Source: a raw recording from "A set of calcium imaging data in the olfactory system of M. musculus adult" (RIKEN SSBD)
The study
The archive holds in vivo two-photon GCaMP recordings from sensory neurons, their axon terminals in glomeruli, and mitral/tufted (M/T) cells of adult mice, made to compare activity during nasal airflow and during odors at several dilutions. Most are narrow strips scanned at about 28 Hz to follow single sniff cycles.

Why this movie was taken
It is one odor trial of many, not chosen for its content. A tracheotomized mouse receives artificial sniffing, one cycle per 0.6 s (inferred), and ethyl hexanoate 1:100 (inferred from the label) for 12 s. Onset is not recorded; about 55 s is inferred, which would put the end near 67 s. The GCaMP3 signal is thought to come from M/T dendrites in glomeruli. Both panels show the same 449 x 24 µm strip, 0.66 µm per pixel. Top: fluorescence (gray). Bottom: dF/F against the 48-53 s mean; black no change, red +30%, yellow +80%, white +150% or more, blue -25%, cyan -50%, blurred by 4 µm. 273 frames, 0.102 s apart, each the mean of 3 scans, cover 48.0-75.8 s of an 81 s recording. Motion and bleaching are uncorrected.

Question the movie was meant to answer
Does M/T calcium signal change around the odor exposure, and if so when, where along the strip, and with what relation to the sniff cycle?

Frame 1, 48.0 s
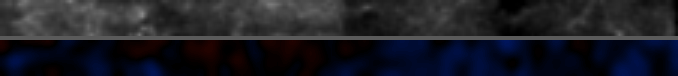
The strip crosses the glomerular layer of the olfactory bulb, where mitral and tufted (M/T) cells probably supply the GCaMP3 signal through their apical dendritic tufts. Sensory neurons expressing the same odorant receptor converge on each glomerulus and release glutamate onto these tufts. The M/T cells depolarize, calcium enters the dendrites, and GCaMP3 brightens, while periglomerular and other interneurons limit the excitation and can push it below baseline. Other work shows that many sensory neurons also respond to airflow itself, so each artificial sniff may modulate M/T cells even without odor. Ethyl hexanoate should excite some glomeruli and suppress or spare others, possibly changing strength or timing within the 0.6 s cycle.

The network now appears to be at its pre-odor baseline, about 7 s before the inferred onset. Fine bright processes and mottled neuropil fit dendritic tufts, and the dark gaps may be vessels or unlabelled cells. The straight step in brightness at mid-strip looks more like a scan join than a glomerular border. Calcium signal lies slightly above the 48-53 s mean in patches of the brighter half and slightly below it across much of the dimmer half. Such weak differences could reflect sniff phase, spontaneous activity, motion or noise; one frame cannot separate them.

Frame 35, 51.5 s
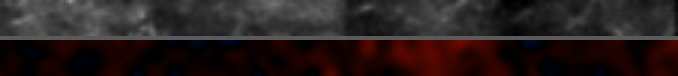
The M/T dendrites are still at pre-odor baseline, but that baseline is rhythmic: calcium signal along the whole strip rises and falls together about every 0.6 s, the inferred sniff cycle. Each swing is only about 5% either side of the mean, reaching 8% at the far end of the dimmer half. The dip at 48.6 s falls near a trough of this rhythm, and the rises at 49.1 and 51.5 s near crests. At 51.5 s the tufts between the brightness step and the next dark gap stand highest, at about 8%. This stretch spans 80-100 µm, about the size of a mouse glomerulus (median effective diameter 78 µm, PMC12686850), so its tufts may share input from one receptor type.

Nasal airflow is the likeliest driver. In other work sensory neurons and M/T cells lock to the sniff without odor, partly through mechanosensation (PMC7378796). Labelled processes show no sideways movement at this rhythm, but because all stretches swing in step, a small cyclic focus shift could still contribute. An odor response will have to exceed this rhythm or outlast it.

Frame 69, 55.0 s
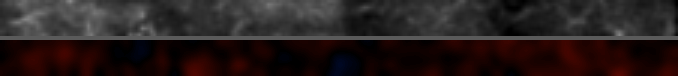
The M/T dendrites show no odor response yet as the inferred onset nears; their weak sniff-rhythm activity continues. All stretches keep rising and falling together every 0.6 s, as expected if airflow drives many receptor types in common. On top of this lie slower, small differences. The tufts between the brightness step and the dark gap reach about 12% at 52.1 s, when most of the strip is also raised, then crest lower, near 2% at 52.6 s and slightly below the mean at 53.2 and 54.3 s. A brief spontaneous calcium transient could explain this, but a small focus change could look the same.

Beyond the gap the crests stay at about 7-10% over the same cycles. This is a difference in crest height, not an opposite rhythm, so it does not by itself show that the two stretches belong to glomeruli with different inputs. The variation in crest height from cycle to cycle does not argue against sniff locking: the timing of the crests is regular even though their size is not. At 55.0 s the strip is at another weak crest, 2-6% above its mean.

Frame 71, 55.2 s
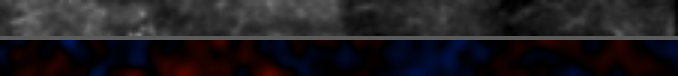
The M/T dendrites still show no odor response at the inferred onset; they are passing from a crest of the baseline rhythm toward its trough. Calcium signal sits about 2-6% above its reference mean along the strip at 55.0-55.1 s. By 55.2 s it has fallen by about 5% or less, leaving the tufts between the brightness step and the dark gap about 3% below the mean and the rest close to it.

The size and timing of this drop match the falling flank of the swing that the whole strip has made every 0.6 s since the start, so neither odor-evoked inhibition by periglomerular cells nor random flicker is needed to explain it. GCaMP3 decays slowly enough that its trace of each sniff is a shallow wave rather than a sharp spike. The processes keep their sideways positions, though a focus shift locked to the same cycle remains possible. The dendrites are therefore near the low point of their airflow rhythm when odor is expected to arrive.

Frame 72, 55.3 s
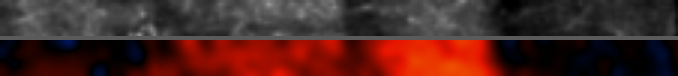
The M/T dendrites now show what is probably the start of the odor response. Between the brightness step and the dark gap, their calcium signal climbs from just below baseline to about 30-40% above it within about 0.1 s, beyond the earlier fluctuations. A fast rise across some 80 µm of tuft suggests that many dendrites were depolarized together, as expected if sensory axons of one receptor type release glutamate in a shared glomerulus. External tufted cells and dendritic coupling, known from other work, could sharpen this synchrony.

Tufts in the adjoining part of the brighter half rise in the same moment but more weakly, about 20%. The response stops abruptly at the dark gap, beyond which signal stays near baseline, as it does toward the opposite end. This pattern, with processes holding position, argues against a uniform focus shift and makes the gap a likely glomerular border.

The rise starts about 0.2-0.3 s after the last baseline crest, close to the trough of the airflow rhythm, when signal should still have been low. In three other trials of this strip it starts at the same point in the cycle, so odor probably reaches the receptors at a fixed sniff phase. Its persistence remains untested.

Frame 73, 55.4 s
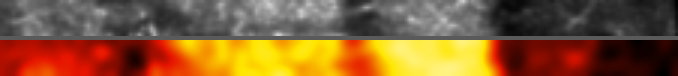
The odor response, probable at 55.3 s, is now strong, and two groups of M/T tufts are responding almost together. Between the brightness step and the dark gap, calcium signal roughly triples, from about 30% to about 95% above baseline. GCaMP3 itself takes time to brighten, so the underlying glutamate release and depolarization probably began slightly earlier.

Tufts in the adjoining part of the brighter half climb from about 20% to about 70%. They started within the same 0.1 s and cross equal levels only about 0.03-0.04 s later, so they may be recruited a little later or simply climb less steeply. A narrow, dim band with a weaker rise, about 40%, separates the two groups just past the step, suggesting two neighbouring glomeruli. A border may therefore lie near the step, which I had put down to a scan join alone.

The far end of the brighter half reaches about 27%, and the oblique process beyond the gap about 20%; both cross equal levels about 0.1 s after the middle tufts. In other work, onset latency is set largely by glomerulus and spreads over about 150 ms (PMC6397951), so different receptor inputs could explain this order. Processes hold position while brightening, which favours calcium over movement.

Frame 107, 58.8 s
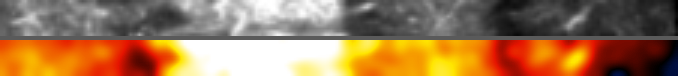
The odor response now splits into two time courses, as expected if the two tuft groups belong to different glomeruli. Both pass 150% above baseline by 56.0 s, where the display saturates; the fluorescence itself suggests both peak near 190-200%. Tufts between the brightness step and the dark gap fade from about 57 s to roughly 60-70% by 58.8 s, while their neighbours across the step stay near 150%. Similar in onset and size, the two groups differ mainly in how long they last.

The odor is presumably still on, and bleaching would not spare one group. Receptor adaptation or periglomerular inhibition of axon terminals and tufts probably weakens the drive unevenly.

Sniff locking is now plain. The far end of the brighter half peaks near 90% at 56-57 s and swings between about 60 and 90% each 0.6 s; the oblique process beyond the gap swings with it, by roughly as much. Both swings are about twice the pre-odor size. Around 57.6 s the fading middle tufts crest while these two are at a trough. Such opposition between stretches cannot come from one shared movement or light change, so sniff timing probably differs between glomeruli. The oblique process, up to 80% amid weaker signal, is probably an active dendrite rather than scattered light.

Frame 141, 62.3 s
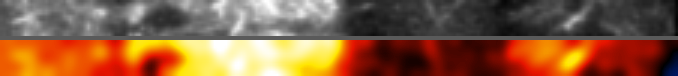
The M/T tufts between the brightness step and the dark gap lose most of their odor response, although the odor is presumably still on. Averaged over each sniff, their calcium signal falls from about 60% to 35% by 60.0 s, 29% by 61.2 s and 15% by 62.3 s. A slightly larger crest at 61.3 s briefly interrupts the decline. GCaMP3 usually decays within a second, so this slow fall probably tracks weakening drive. In other work glomerular glutamate release itself often adapts during odor, to a degree that varies between glomeruli and concentrations, and M/T calcium follows it (PMC8059884). Local inhibition of the tufts could add to this.

Their neighbours across the step decline only to about 120%, and the far end of the brighter half holds near 50%. Tufts beyond the gap, including the oblique process near 80%, also persist and now exceed the middle stretch.

Two sniff phases are clear: the middle tufts and their neighbours crest together, while the far end and the oblique process crest about 0.2 s later, near the others' trough.

A spot about 10 µm wide beside the dark hole brightens from about 61 s, reaching 80%. It shows almost no sniff rhythm, so it may be a slowly active cell body or glial cell rather than tuft; a local focus change remains possible.

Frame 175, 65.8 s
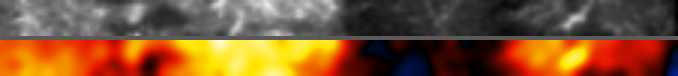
The M/T tufts between the brightness step and the dark gap have now essentially lost their response, before the inferred odor end near 67 s. Their calcium signal still crests at about 15% at 62.9 s, then flickers within about 10% of baseline from 64.7 s, with patches slightly below it by 65.8 s. Inhibition by periglomerular cells could cause this undershoot, but it is shallow and patchy enough for bleaching, focus drift or noise to explain it.

Their neighbours across the step decline slowly, to about 95% averaged over a sniff, yet still swing by about 10% either side of that with each cycle. The oblique process beyond the gap, brightest near 80-95%, and the far end of the brighter half swing almost as much and crest about 0.2 s after the neighbours. Odor therefore still drives these groups sniff by sniff, each at its own phase. The middle group's loss is local, probably through adaptation of its own receptor input or inhibition within its glomerulus; its remaining swing is only about 4%.

The spot beside the dark hole brightens to nearly 100% around 64.5 s and is already fading by 65.8 s, slowly and without sniff rhythm. It behaves like a separate, slow calcium event, though a local focus change is not excluded.

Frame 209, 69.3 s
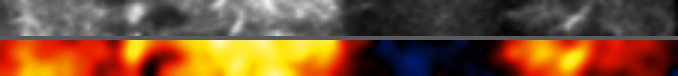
The M/T tufts across the brightness step respond to what is probably the end of the odor by becoming more active, not less. Averaged over each sniff, their calcium signal sags to about 88% by 66.8 s, then rises from 67.1 s to about 110% at 67.9 s and eases to about 90% by 69.3 s. The strong sniff-locked dips disappear as this rise begins, and the far end and the oblique process return to a small swing close to their pre-odor phase. These changes come together about 12 s after the response began, and recur at the same time in three other trials of this strip, so they are better explained by odor offset than by flicker or lingering odor.

Filling of the dips suggests that odor, besides exciting these tufts, had brought inhibition in each sniff, which is now released. An off-response inherited from the sensory input would look alike. Some excitation must outlast the odor, because GCaMP3 decay alone would have lowered the signal within about a second.

The middle tufts remain near or slightly below baseline, with no clear off-response. Beyond the gap, the oblique process holds near 80-90%.

The spot beside the dark hole fades to about 40% near 67.2 s, then returns to nearly 90%. It waxes and wanes, also differently timed, in the other trials, which favours a slow calcium event in one cell over lasting displacement.

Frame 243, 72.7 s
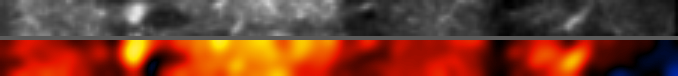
The M/T tufts now diverge again: the middle group regains calcium signal while the odor-activated groups slowly decline, as expected if odor drive is gone and its after-effects are fading about 5 s after the inferred offset. Averaged over each sniff, the middle tufts sit about 4% below baseline until about 70.4 s, cross it near 71.3 s and reach about 13% by 72.7 s, with single moments near 22%, above their pre-odor crests of about 12%. Their sniff rhythm grows with this recovery and is shifted by about half a cycle from before the odor. So this is neither a uniform focus change nor simply the old baseline returning, and the reversal argues against bleaching as the cause of the undershoot. Receptor input recovering from adaptation, or release from inhibition linked to the active neighbours, could explain it; the same rise in three other trials shows that it follows the odor.

Tufts across the step ease to about 55%, the far end of the brighter half to about 27%, and the oblique process to about 65% at its brightest. Tufts beyond it stay about 10% above baseline on average, touching it only at the trough of each sniff. A decline over seconds outlasts GCaMP3 decay, suggesting persistent firing or some lingering odor. The spot beside the dark hole stays near 95%, without rhythm.

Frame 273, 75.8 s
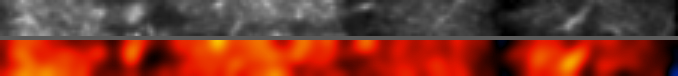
The M/T tufts end the movie in two opposite states: those across the brightness step are still losing their odor after-response, while the middle group is more active than before the odor. Averaged over each sniff, the neighbours ease from about 55% at 73.2 s to about 38% by 75.4 s; the sharp fall from 73.2 to 73.8 s is partly one sniff swing on this slow decline, 6-7 s after the inferred offset.

The middle tufts rise and fall between about 13 and 38% with every sniff, around a mean that climbs to about 25%. Their swing is about twice its pre-odor size and shifted by nearly half a cycle, and the three other trials show the same. This supports renewed sniff-locked drive, by recovery from adaptation or release from inhibition, over ordinary baseline fluctuation. Airflow alone could supply that drive, with a changed balance of excitation and inhibition.

The far end of the brighter half drifts up slightly, to about 35%, the oblique process holds near 60-70% at its brightest, and tufts beyond it stay about 10-20% above baseline, all still sniff-modulated. Slow focus changes could account for drifts this small. The spot beside the dark hole fades to about 50%. The strip has not fully returned to baseline.

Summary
Olfactory sensory neurons expressing the same receptor converge on a glomerulus and excite M/T dendritic tufts. Calcium entry brightens GCaMP3, while local interneurons restrain the response.

From 48.0 to 55.2 s, the M/T tufts rose and fell together every 0.6 s, the inferred sniff cycle, by only about 5-8%. At 55.3-55.4 s, tufts in the middle stretch, between the brightness step and the dark gap, and their neighbours in the brighter half rose almost together (lag about 0.04 s); both exceeded 150% by 56.0 s and probably peaked near 190-200%. The far end of the brighter half and the oblique process beyond the gap followed about 0.1 s after the middle tufts.

The middle tufts faded to 60-70% by 58.8 s, about 15% by 62.3 s and near baseline by 64.7 s, before the inferred odor end near 67 s. The neighbours still averaged about 95% at 65.8 s and the oblique process was 80-95%, both swinging with every sniff. At 67.1-67.9 s the neighbours rose again from 88 to 110% as their sniff-locked dips vanished, then declined to about 38% by 75.4 s. The middle tufts recovered to about 25% from 72 s. Adaptation or inhibition probably differs between glomeruli.

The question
The movie answers all three parts, for one odor and strip. When: M/T calcium rises at 55.3 s, the response changes abruptly at about 67.1 s, 12 s later, and part of it outlasts the movie. Where: strongest on both sides of the brightness step, transient in the middle stretch, and sustained but weaker beyond the gap and at the brighter half's far end. Glomerular identity is inferred.

Sniff cycle: a 0.6 s rhythm runs throughout. Before odor all stretches swing in phase, so airflow-driven input is likely but cyclic focus movement is not excluded. During odor the swings grow to about 10% or more either side of the mean in the sustained groups, and two phases appear: the middle tufts and their neighbours crest about 0.2 s before the far end and the oblique process. The neighbours are shifted by about half a cycle from their pre-odor phase, the far end by about 0.1 s. Shared movement or lamp changes would not give opposite swings. The phases change sharply at the dark hole and the dark gap. Three other trials of this strip repeat the onset, offset and phase patterns. There is no odor-free trial, and the airflow itself is not recorded, so the true inhalation phase is unknown.

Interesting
1. Odor shifts sniff phase differently in neighbouring tuft groups, so timing as well as strength carries odor information here. It could come from receptor-specific input timing, or from inhibition that reverses the swing. The phase split is convincing; its cause is unknown. Recording nasal flow and imaging sensory axon terminals alongside M/T tufts, with airflow alone and with odor, then blocking GABA receptors, would separate these.

2. Two groups with nearly the same onset and size lose their responses at very different rates. In other work glomerular glutamate release adapts to different degrees and M/T calcium follows it (PMC8059884), which favours the input, but inhibition within each glomerulus remains possible. Imaging glutamate and calcium together in these glomeruli would test it.

3. Tufts across the step rise at odor offset, and the middle group returns about 5 s later, above its pre-odor level and at a new sniff phase. Release from odor-linked inhibition could explain both; confidence is moderate, because an off-response in the sensory input would look the same. Varying odor duration should move both events with the offset, and a photoionization detector would exclude lingering odor.

